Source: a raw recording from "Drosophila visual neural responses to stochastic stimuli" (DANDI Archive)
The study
The authors alter ion channel expression in single cell types of the fly's motion-detection circuit and ask how the timing of excitatory and inhibitory signals relates to the speed tuning of motion detection. Mi1 neurons are excitatory medulla inputs to the direction-selective T4 cells, which respond to moving light edges.

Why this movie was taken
It is one of many recordings of neural activity during visual stimulation, and was not chosen for what it shows. This is a control female (Mi1_GC6f, no manipulation listed); other flies in the set carry RNAi in Mi1. The optic lobe of a living fly is imaged by two-photon microscopy (930 nm excitation). The single grey panel shows GCaMP6f in Mi1 neurons, brighter when calcium rises. The clip is a late excerpt (raw frames 9257-10036 of 11368), 0 to 59.69 s, with four raw frames averaged per movie frame, about 0.31 s apart at the stated 13 Hz (the file's series header says 3 Hz, taken to be an error). Averaging hides faster changes. Light smoothing and fixed contrast were applied. Frames appear already motion-corrected, so black margins or jumps may occur; stripes or uniform flicker are probably stray stimulus light. The stimulus during this clip, its timing and the scale are not recorded; orientation may be rotated or mirrored. No structures are labelled.

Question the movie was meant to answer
Does calcium in Mi1 neurons of a control fly change over time during a visual-stimulus session, and if so, where and how?

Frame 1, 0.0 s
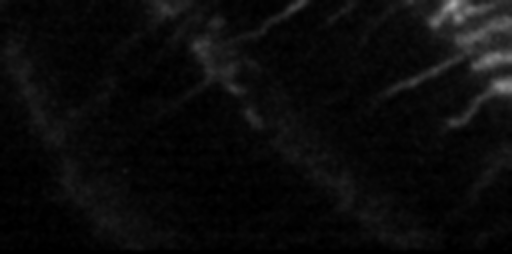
Each Mi1 neuron serves one column of the fly's medulla, the retina-like map behind the eye. From other work, its dendrites sit mainly in layers M1 and M5, and its axon ends in M9-M10 (PMC5991427), where it releases acetylcholine onto T4 dendrites. Photoreceptors drive L1, which hyperpolarizes when light increases. L1's glutamate inhibits its targets through chloride channels, so brightening releases Mi1 from inhibition. L1 is not the whole story: GABA receptors also shape Mi1's light response, especially its sustained part (PMC6845231). Mi1 then depolarizes, mostly with graded potentials, and voltage-gated calcium channels open. GCaMP6f reports that calcium, smoothed by its own kinetics and the averaging here. T4 combines this excitation with inhibition from neighbouring columns, so Mi1's timing helps set speed tuning. This control fly shows the unmanipulated response.

The plane cuts several Mi1 columns lengthwise: thin, roughly parallel neurites run between a cluster of thick, bright arbors and two fainter bands crossing them. Another recording of this fly, in the same orientation, shows cell bodies just outside the far band, where Mi1's somata lie beside M1. The far band is therefore probably M1, the middle band M5, and the thick cluster the M9-M10 terminals that face T4. The terminals outshine the bands, but one frame cannot separate higher calcium from more indicator or better focus, so this is a starting level rather than evidence of activity.

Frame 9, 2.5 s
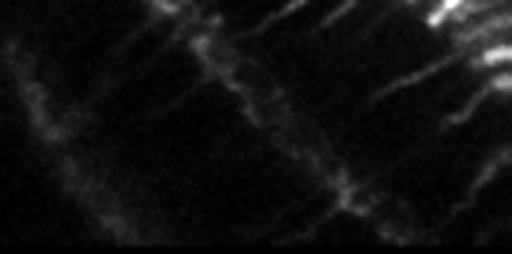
Calcium probably rises in several Mi1 columns over this interval, but unequally. After a brief dim moment at 0.3 s, one terminal arbor in the thick cluster (the second cluster arbor) and both bands brighten by 0.9 s. Another, cut by the field margin (the edge arbor), follows at 1.2-1.5 s, while the diffuse arbor between these two and the long neurite beside them change little. Stray stimulus light or a uniform change in detection would have lifted them all.

The largest gain is in a star-shaped patch of the probable M5 band, which brightens about threefold and becomes distinct from 1.5 s, together with the neurite leaving it. This fits calcium filling that column's arbor ahead of its neighbours, though a small focus change may sharpen it. Such differences would be expected if each column's patch of visual space brightened at a different moment, releasing that Mi1 from inhibition. The stimulus is unknown, so this is a guess. Brightening in the dendritic layers and the terminals alike fits depolarization spreading along the cell to the endings that excite T4.

At 1.8 s both bands and the second cluster arbor dim for a single frame, which is more likely brief brain movement than a change in drive.

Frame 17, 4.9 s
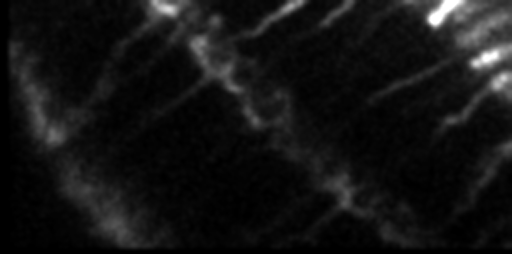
Mi1 calcium probably keeps climbing, column by column, rather than dipping first. The second cluster arbor and the probable M1 band brighten on through 3.4 s, while the edge arbor holds nearly level until 4.6 s. From 4.3 s another column joins in: the neurite that runs into the middle band's meeting point more than doubles in brightness, and the meeting point and the far band below it brighten with it. By 4.9 s the edge arbor has gained about a third and the neurite's whole column is strong, while the long neurite beside the arbors has faded slightly.

That unevenness argues against stray light or a uniform change in detection, and a rise shared along one column fits depolarization of a whole Mi1 cell, from dendrites to terminals. Release from inhibition at slightly different moments in different columns could explain the staggered start, with each column exciting its T4 cells in turn, but the stimulus is unknown. The edge arbor changes from a smooth to a beaded outline near 3.4 s, so the plane also moves a little and the size of the arbor's gain is uncertain.

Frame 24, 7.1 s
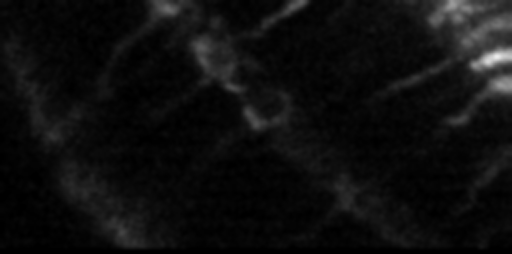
Mi1 calcium probably falls, recovers briefly and falls again, with the columns parting company at the end. Both bands dim by 5.2-5.5 s, then brighten at 5.8-6.2 s along with the neurites joining them, while the edge arbor gains little. That unevenness argues against a uniform change in detection. A short depolarization in some columns would fit.

From 6.5 s the second cluster arbor, the star-shaped patch and the far band lose about half their signal together by 7.1 s. The edge arbor and the middle band's ring stay close to their earlier level. The second cluster arbor seems to lose its solid rod shape mainly because it sinks into the haze of its diffuse neighbours. A coordinated loss in terminal, M5 patch and M1 band, with other columns spared, fits inhibition returning to some Mi1 cells first, closing their calcium channels and reducing their excitation of T4. The edge arbor also changes from beaded to smooth, so a small movement contributes, but it would not easily single out these parts.

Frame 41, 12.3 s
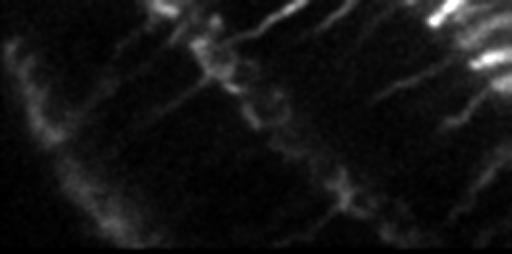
Mi1 calcium probably falls across many columns, stays low for a second or two, then rises at all three levels. The bands and cluster arbors dim through 8.9 s to less than half of their earlier peak in the far band; motion blurs 9.8 s, so that frame says little. The return is staggered. The edge arbor, a probable T4-facing terminal, climbs from 10.2 s and is very bright by 11.4 s. The star-shaped M5 patch follows from about 10.5 s, and the far band and the second cluster arbor gain mostly between 11.1 and 12.3 s. The long neurite beside the arbors changes far less, which argues against stray light or a uniform change in detection.

The rise is broader than the earlier ones. Inhibition lifting from many columns would explain it, letting calcium enter dendrites and the terminals that feed T4, with the second or so between structures reflecting different columns. Without the stimulus this is a guess. Neurites joining the bands become distinct as the cells brighten, as expected if they fill with calcium too, though better focus may add a little.

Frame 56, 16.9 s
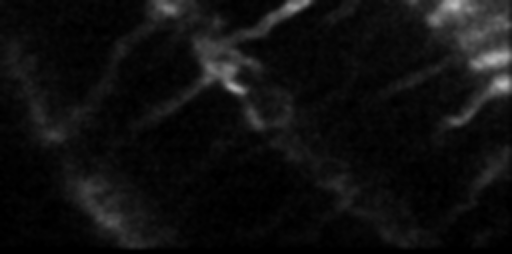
Mi1 calcium probably stays raised across most columns for about three seconds, then one column surges while others fall. The far band, probably M1, is brightest at 12.9 s, dips by about a quarter at 13.8-14.2 s and recovers by 15.1 s, while the edge arbor holds its level and the long neurite stays faint. From 15.7 s the edge arbor and then the star-shaped patch start to decline.

At 16.3-16.6 s the column running through the middle band's meeting point brightens sharply. Its incoming neurite, the meeting point, the neurite leaving it and a patch of the far band all rise together, the meeting point by about half, just as the second cluster arbor and the star-shaped patch fade. A gain shared along one cell from M1 through M5 and onward fits depolarization of that single Mi1 neuron. Its patch of visual space may have brightened later than its neighbours', or its inhibition may have returned later, but the stimulus is unknown. By 16.9 s most of the far band has faded, yet this column's neurite and meeting point remain strong. That frame is slightly blurred and the plane may have shifted, so the exact size of the surge is uncertain.

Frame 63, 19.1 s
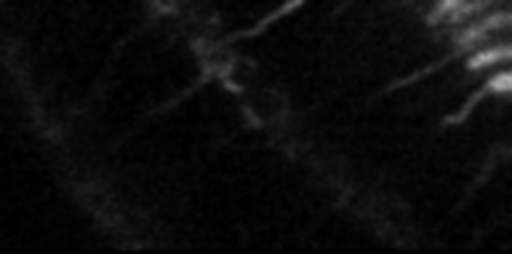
Calcium probably lingers in one Mi1 column after its neighbours have fallen, then clears. The column through the middle band's meeting point stays well above its resting level and brightens again at 17.8 s: its incoming neurite, the meeting point and the lower part of the far band rise together, by about a quarter in the meeting point and the band. The star-shaped patch and the second cluster arbor stay low throughout, and the neurite joining the bands fades. Neurites keep their widths over these frames, so a real difference in calcium between columns explains this better than defocus.

Between 18.8 and 19.1 s the meeting point loses about a third of its signal and both bands become very faint. Inhibition returning to this last column would close its calcium channels and end its excitation of T4, but the stimulus is unknown. The edge arbor, already low, and the long neurite barely change through 18.8 s, which argues against a uniform loss of detection. The kinked neurite's arbor brightens slightly at the end, so the columns do not share one timing.

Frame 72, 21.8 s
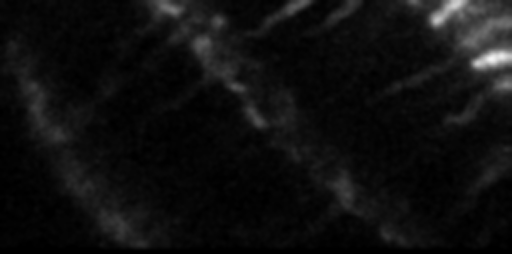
Calcium in Mi1 probably falls to a low point near 20.0-20.3 s and then rises at all three levels, fastest at the end. At the low point the neurites blur along with the arbors and bands, so defocus deepens it. The recovery is better supported: by 21.5 s the edge arbor has gained by about half and the far band by about a third, while the neighbouring arbor and long neurite change little.

Between 21.5 and 21.8 s the edge arbor brightens by nearly half again, the second cluster arbor and the star-shaped M5 patch rise by more than half, and both bands strengthen, while the kinked neurite's arbor has not yet risen. This argues against stray light and fits inhibition lifting from some columns before others, with calcium entering both the dendritic layers, M1 and M5, and the T4-facing terminals. The kinked neurite is blurred in this last frame, so a small movement makes the comparison with its column uncertain.

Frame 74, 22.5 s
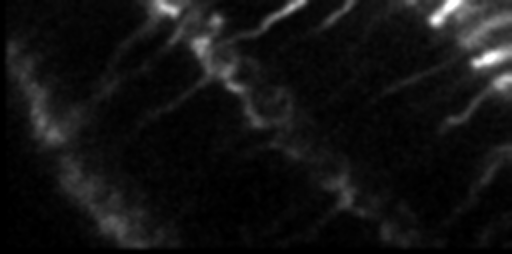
Mi1 calcium probably goes on rising in the dendritic layers while the terminal that led the rise levels off. Between 21.8 and 22.5 s the far band, probably M1, gains about 60%, the M5 meeting point about 70%, and the ring and the second cluster arbor also brighten. The edge arbor hardly changes after 22.2 s. The kinked neurite's column now joins in, its arbor brightening by more than half, so it starts about a third of a second behind the edge arbor.

This fits depolarization reaching more columns as inhibition stays low, with continued calcium entry keeping their T4-facing terminals active. Slow GCaMP6f decay alone could hold a signal up for part of a second, but it could not produce these gains. Focus improves at the same time, since the kinked neurite becomes narrow and distinct, so part of the gain in that column may be the plane settling. The long neurite does not brighten, which makes better focus or detection an unlikely cause of the wider rise.

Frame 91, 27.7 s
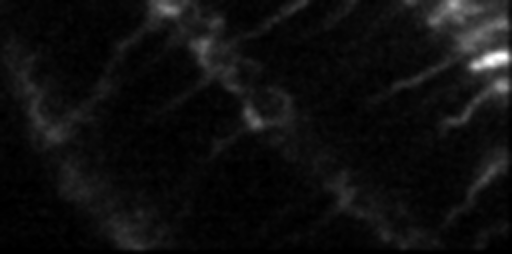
Mi1 calcium probably stays raised, with brief dips, for about four seconds and then falls in most columns. The far band and the M5 patches dim at 24.6 s and again at 25.5 s, but recover each time, and at 26.2 s the far band and the neurite joining the bands are brighter than before. The edge arbor stays high throughout. Continued calcium entry fits this better than indicator decay, perhaps because the stimulus keeps changing, though brief movement could cause some of the one-frame dips.

After 26.5 s the decline is broad. By 27.7 s the far band has lost half of its signal, and the second cluster arbor and the star-shaped patch fade too, while the ring, the edge arbor and the long neurite hold. Inhibition returning to some columns before others would produce this, reducing their excitation of T4. A short neurite beneath the ring becomes clearer and the kinked neurite's arbor is cut closer to the margin, so the plane shifts slightly and may deepen the last step. The edge arbor's persistence could mean a column with later timing.

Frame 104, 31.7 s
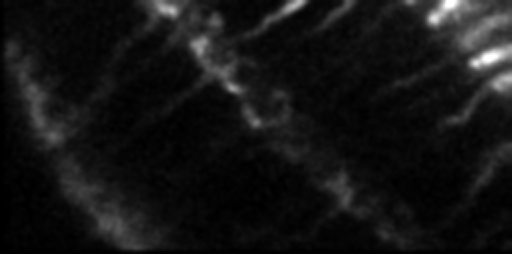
Mi1 calcium probably declines for about three seconds across many columns, then rises abruptly at all three levels. The edge arbor drops at once after 27.7 s, rebounds partly by 29.2 s and then dims again to 30.5 s while keeping its rod shape. The far band fades more steadily, to about half by 31.1 s. The ring keeps its outline and loses little, so calcium clearance with little new entry explains this better than defocus does. Inhibition returning to these columns would produce it. At 31.1 s the neurites blur, so a focus change deepens the low point.

Within 0.6 s, by 31.7 s, the far band and the M5 meeting point brighten about threefold, the star-shaped patch and both solid terminal arbors rise steeply, and the kinked neurite's arbor doubles. The long neurite changes far less. Such a nearly simultaneous start in dendritic layers and T4-facing terminals fits inhibition lifting from many columns together. Brain movement is small at this moment, so it can account for only part of the jump. The edge arbor's dimming shows that its earlier brightness was not due to abundant indicator alone.

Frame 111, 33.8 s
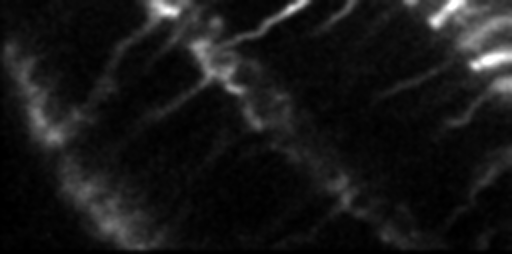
Mi1 calcium probably stays raised for these two seconds in most columns and still grows in the dendritic layers. The edge arbor remains very bright and rod-shaped, and the far band, probably M1, gains about a quarter by 32.3 s and keeps much of it. In other work GCaMP6f decays within a few hundred milliseconds, so slow indicator decay alone is unlikely to sustain this; continued calcium entry, with inhibition of Mi1 still low, would. The edge arbor is close to the display maximum, however, so a modest change there could be hidden.

The columns are not in step. The star-shaped patch and the second cluster arbor lose about a fifth or more of their signal after 32.3 s, and the kinked neurite's arbor dims only at 33.5-33.8 s. Renewed inhibition of single columns could explain this, but the long neurite and those entering and leaving the middle band become more continuous by 33.8 s, so focus also moves and the local declines are tentative.

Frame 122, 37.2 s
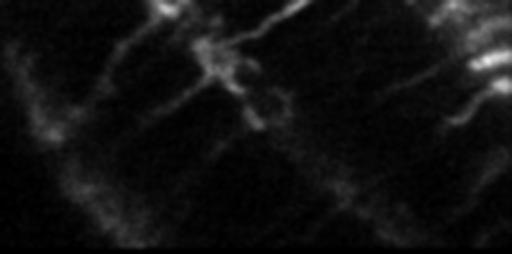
Mi1 calcium probably climbs to its strongest level so far and then falls quickly. From 33.8 s the far band, probably M1, the M5 meeting point and the neurites joining them brighten further, reaching a broad maximum at about 34.5-36.3 s. The far band is then some four to five times as bright as at the 31.1 s low. The edge arbor also stays very bright, and the kinked neurite's arbor recovers from its brief dimming. Continued calcium entry is needed for this, and a terminal held depolarized would keep exciting T4.

After 36.3 s the fall differs between columns. The second cluster arbor and the star-shaped patch lose about 40% by 37.2 s, when the far band has also dropped by about half. The meeting point declines more slowly and the kinked neurite's arbor hardly at all, so detection has not dropped uniformly. Inhibition returning to some columns before others would close Mi1's calcium channels and reduce excitation to T4, but the stimulus is unknown. The second cluster arbor looks diffuse partly because it no longer outshines its neighbours. A short neurite appears beneath the ring, so a small shift of the plane may add to the fall.

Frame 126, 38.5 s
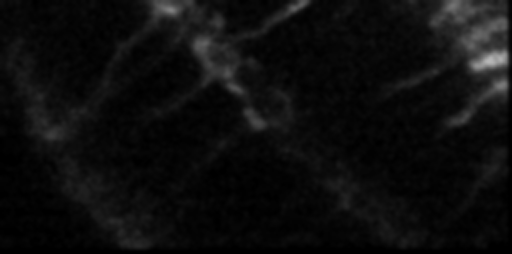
Mi1 calcium probably keeps falling in several columns, continuing the decline that began after 36.3 s. The edge arbor dims from 37.5 to 38.5 s while keeping its beaded rod shape, and the far band and the middle band's ring and meeting point fade over the same second with recognisable outlines. The meeting point, which had held out longest, now loses about 40%. The fall takes longer than GCaMP6f's usual decay of a few hundred milliseconds, so calcium entry is probably waning gradually, perhaps as inhibition returns, leaving T4 with less excitation.

The long neurite does not dim with them, which argues against a uniform loss of detection. Small movements continue, however: the kinked neurite's arbor is partly cut off at the field margin from 37.8 s, so its apparent shrinkage is not a response, and the kinked neurite blurs slightly at 38.5 s, so defocus may deepen the last step.

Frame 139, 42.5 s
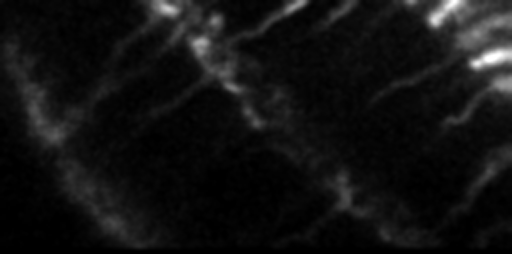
Mi1 calcium probably sinks to its low point near 40.3 s, then recovers at all three levels. The far band loses another half of its signal between 38.5 and 40.3 s while the long neurite stays as clear as before, so detection has not dropped uniformly. The best evidence for renewed calcium entry is the step to 41.2-41.5 s: the edge arbor, a probable T4-facing terminal, gains nearly half, and the far band brightens with similar outlines, while the long neurite changes little. Inhibition lifting would depolarize these columns and restore their excitation of T4.

At 41.8 s the far band and the second cluster arbor dim for one frame as the brain shifts. By 42.5 s the second cluster arbor, the star-shaped M5 patch and the meeting point are all about twice as bright as at 40.6 s, so more columns have joined. The plane has moved a little, which may exaggerate this step.

Similar rises came near 11.4, 21.8 and 31.7 s, roughly ten seconds apart. A repeating stimulus could drive this rhythm. Brain movement recurs in some cycles but not with the same size, so it is a weaker explanation.

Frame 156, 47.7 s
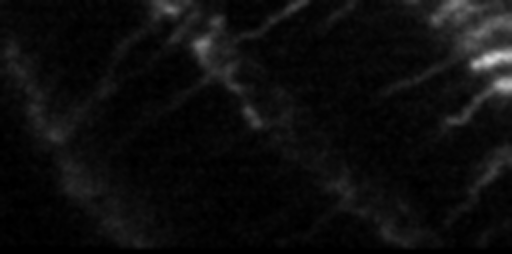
Mi1 calcium probably stays raised in many columns until about 46.2 s, then declines unevenly. Both bands dip at 45.5-45.8 s but recover fully at 46.2 s, when the far band, probably M1, is as bright as at any time in this high phase. This lasts far longer than GCaMP6f decay alone should allow, so calcium entry probably continues or is renewed. The far band then loses more than half of its signal by 47.7 s, and the second cluster arbor and the star-shaped patch fade with it. The edge arbor peaks at 47.1 s before it dims, keeping its rod shape, so its column falls later. Returning inhibition would close Mi1's calcium channels and reduce T4's excitation.

The kinked neurite's arbor remains bright at 47.7 s, so detection has not dropped uniformly. The second cluster arbor looks less solid as it dims, and small focus changes continue.

Similar fades came near 7, 17, 27 and 37 s, which strengthens a ten-second rhythm with roughly five seconds high and five low. Such regularity suggests a timed stimulus, but the rhythm alone cannot establish a visual response.

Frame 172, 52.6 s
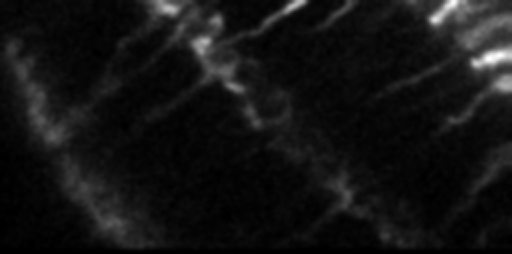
Mi1 calcium probably keeps falling until about 50.5 s, then climbs again at all three levels, extending the ten-second rhythm. The edge arbor, a probable T4-facing terminal, dims in steps, with a brief rebound at 48.9 s, while the far band stays faint. The arbor also blurs at 50.2 s, so defocus deepens the low point. The best evidence for renewed calcium entry runs from 51.1 to 52.6 s: the edge arbor, still rod-shaped, gains about half and the far band doubles while the long neurite barely changes. The second cluster arbor, the meeting point and the star-shaped M5 patch rise over the same time. Inhibition lifting would explain this, restoring excitation to T4.

The column with the kinked neurite departs from the others for a second: its arbor and neurite brighten together at 48.3-49.2 s, when most structures are low, and then fade. It may view another point in space that brightened at that moment. Its arbor lies at the field margin, so movement could contribute, but the neurite farther inside brightens too. By 52.6 s this arbor is rising with the rest.

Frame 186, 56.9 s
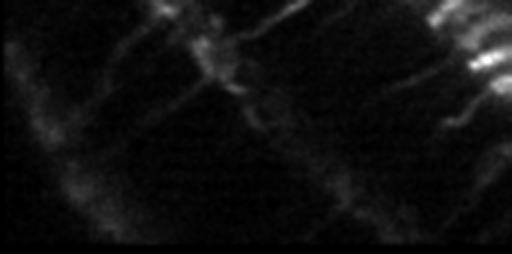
Mi1 calcium probably stays raised in several columns until about 56.3 s, then falls first in the dendritic layers. The far band, probably M1, dips at 54.2 and 55.4 s but recovers each time, and at 56.0 s it is nearly as bright as at its 53.5 s peak. This suggests calcium entry that continues or is repeatedly renewed, though movement could produce some of the one-frame dips. Both bands then fade quickly, and the far band has lost about half of its signal by 56.9 s. Inhibition returning would reduce Mi1's depolarization and, in turn, its excitation of T4.

The edge arbor, a probable T4-facing terminal, fluctuates but remains very bright at 56.9 s, so it does not yet share the decline, and stray light or a uniform loss of detection is unlikely. The kinked neurite's arbor brightens from 56.3 s as the bands fade, although its neurite does not. Its column may have later timing, but the arbor sits at the field margin and the brain is shifting, so movement may add to this. The fade again fits the ten-second rhythm.

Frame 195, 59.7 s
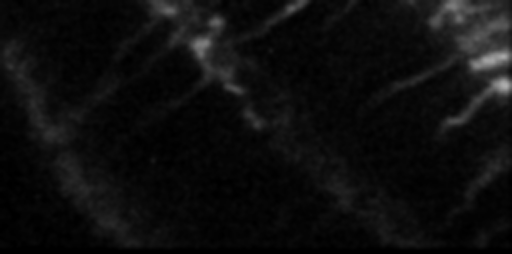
Mi1 calcium probably keeps falling, and the edge arbor now joins the decline. It stays very bright until about 57.8 s, then dims stepwise by about a third to 59.7 s while keeping its rod shape. The second cluster arbor falls over the same time. The long neurite beside them stays at least as clear as at 56.9 s and the kinked neurite remains distinct, so neither stray light nor a uniform loss of detection explains the fall. Waning calcium entry as inhibition returns would fit, and in these probable M9-M10 terminals it would leave T4 with less excitation. The far band, probably M1, had mostly faded earlier and weakens only a little more. The edge arbor's lag could reflect another column's timing. Only a small part of it still reaches the display maximum by 57.8 s, so saturation hides little of its fall.

The brain also moves: it is displaced most near 57.5 s, and a second neurite joining the bands appears. The kinked neurite's arbor is cut by the field margin at the end, so its shrinkage is not a response.

The clip ends near the low point expected from earlier ones at about 20, 31, 40 and 50 s. Mi1 calcium probably does fluctuate in dendrites and terminals, but without the stimulus record, a visual cause remains unproven.

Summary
Each Mi1 neuron carries brightness changes from one point in visual space through the medulla. From other work, brightening releases Mi1 from L1's glutamatergic inhibition, with GABA receptors also shaping the response (PMC6845231); Mi1 depolarizes, calcium enters, and its terminals excite T4 in M9-M10. GCaMP6f reports that calcium. Here the far band is probably M1, the middle band M5 and the thick arbors the T4-facing terminals, because another recording of this fly shows cell bodies just outside the far band.

Most Mi1 columns probably cycle between low and raised calcium, about five seconds each. Lows came near 9-10, 20, 31, 40 and 50 s. After a slower first rise at 1-5 s, sharp rises came near 11-12, 22, 31.5, 41-42 and 51-52 s, and falls near 7, 17, 27, 37, 47 and 57 s. The strongest response came at about 34.5-36.3 s. Between low and high phases the M1 band changes about threefold and the edge arbor nearly twofold. The high phases show brief dips and recoveries (25.5-26.2, 45.5-46.2 s), so calcium entry is probably renewed. Columns did not change equally: one surged alone at 16.3-18.8 s. Small movements blurred some frames and exaggerated some steps.

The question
The movie answers yes for calcium change, but not for its cause. Mi1 calcium very probably changes over time, in M1, M5 and the terminals, unequally between columns. Arbors and neurites keep much the same outlines and widths in high and low phases, and the long neurite shows no cycle, which argues against defocus, stray light or uniform loss of detection as the main cause. Sideways brain displacement is large in some cycles and nearly absent at 11-19 s, although the response there is just as strong. Comparing 20.3 with 35.7 s shows the full range. Amplitudes remain approximate, and without the stimulus record a visual cause is unproven.

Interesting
1. The columns share a roughly ten-second rhythm (about 43 s if the 3 Hz header were right). A weaker ten-second rhythm appears in another control fly, and a strong one in a fly with glutamate-channel RNAi in Mi1, so a stimulus timed by the experiment is more likely than movement in this fly. Another control shows no such rhythm, and this fly's earlier recording is less regular. I am fairly sure of the recurrence, moderately sure that a stimulus drives it. Aligning raw frames to stimulus times, recording in darkness and co-expressing a calcium-insensitive red marker would test this.

2. Structures that lie along one column fluctuate together: the neurite entering the M5 meeting point, that patch, the neurite leaving it and a patch of M1 rise and fall as one, most clearly when they stay bright alone at 16.3-18.8 s. This suggests calcium signals shared through a whole Mi1 cell, with timing that differs between cells. Movement of a tilted plane could mimic part of it. Confidence is moderate. Receptive-field mapping with volumetric imaging would test this.

3. The edge arbor sometimes falls after the M1 band (27.7, 47.1, 57.8 s), and the kinked neurite's column, which otherwise follows the common cycle, brightens alone at 48.3-49.2 s. Terminals may hold calcium longer than dendrites, or these structures may belong to columns with different timing. The second fits better, because the second cluster arbor is also a terminal yet falls early. Confidence is low. Sparse labelling of single Mi1 cells, imaged unsaturated during brief flashes, would compare compartments directly.

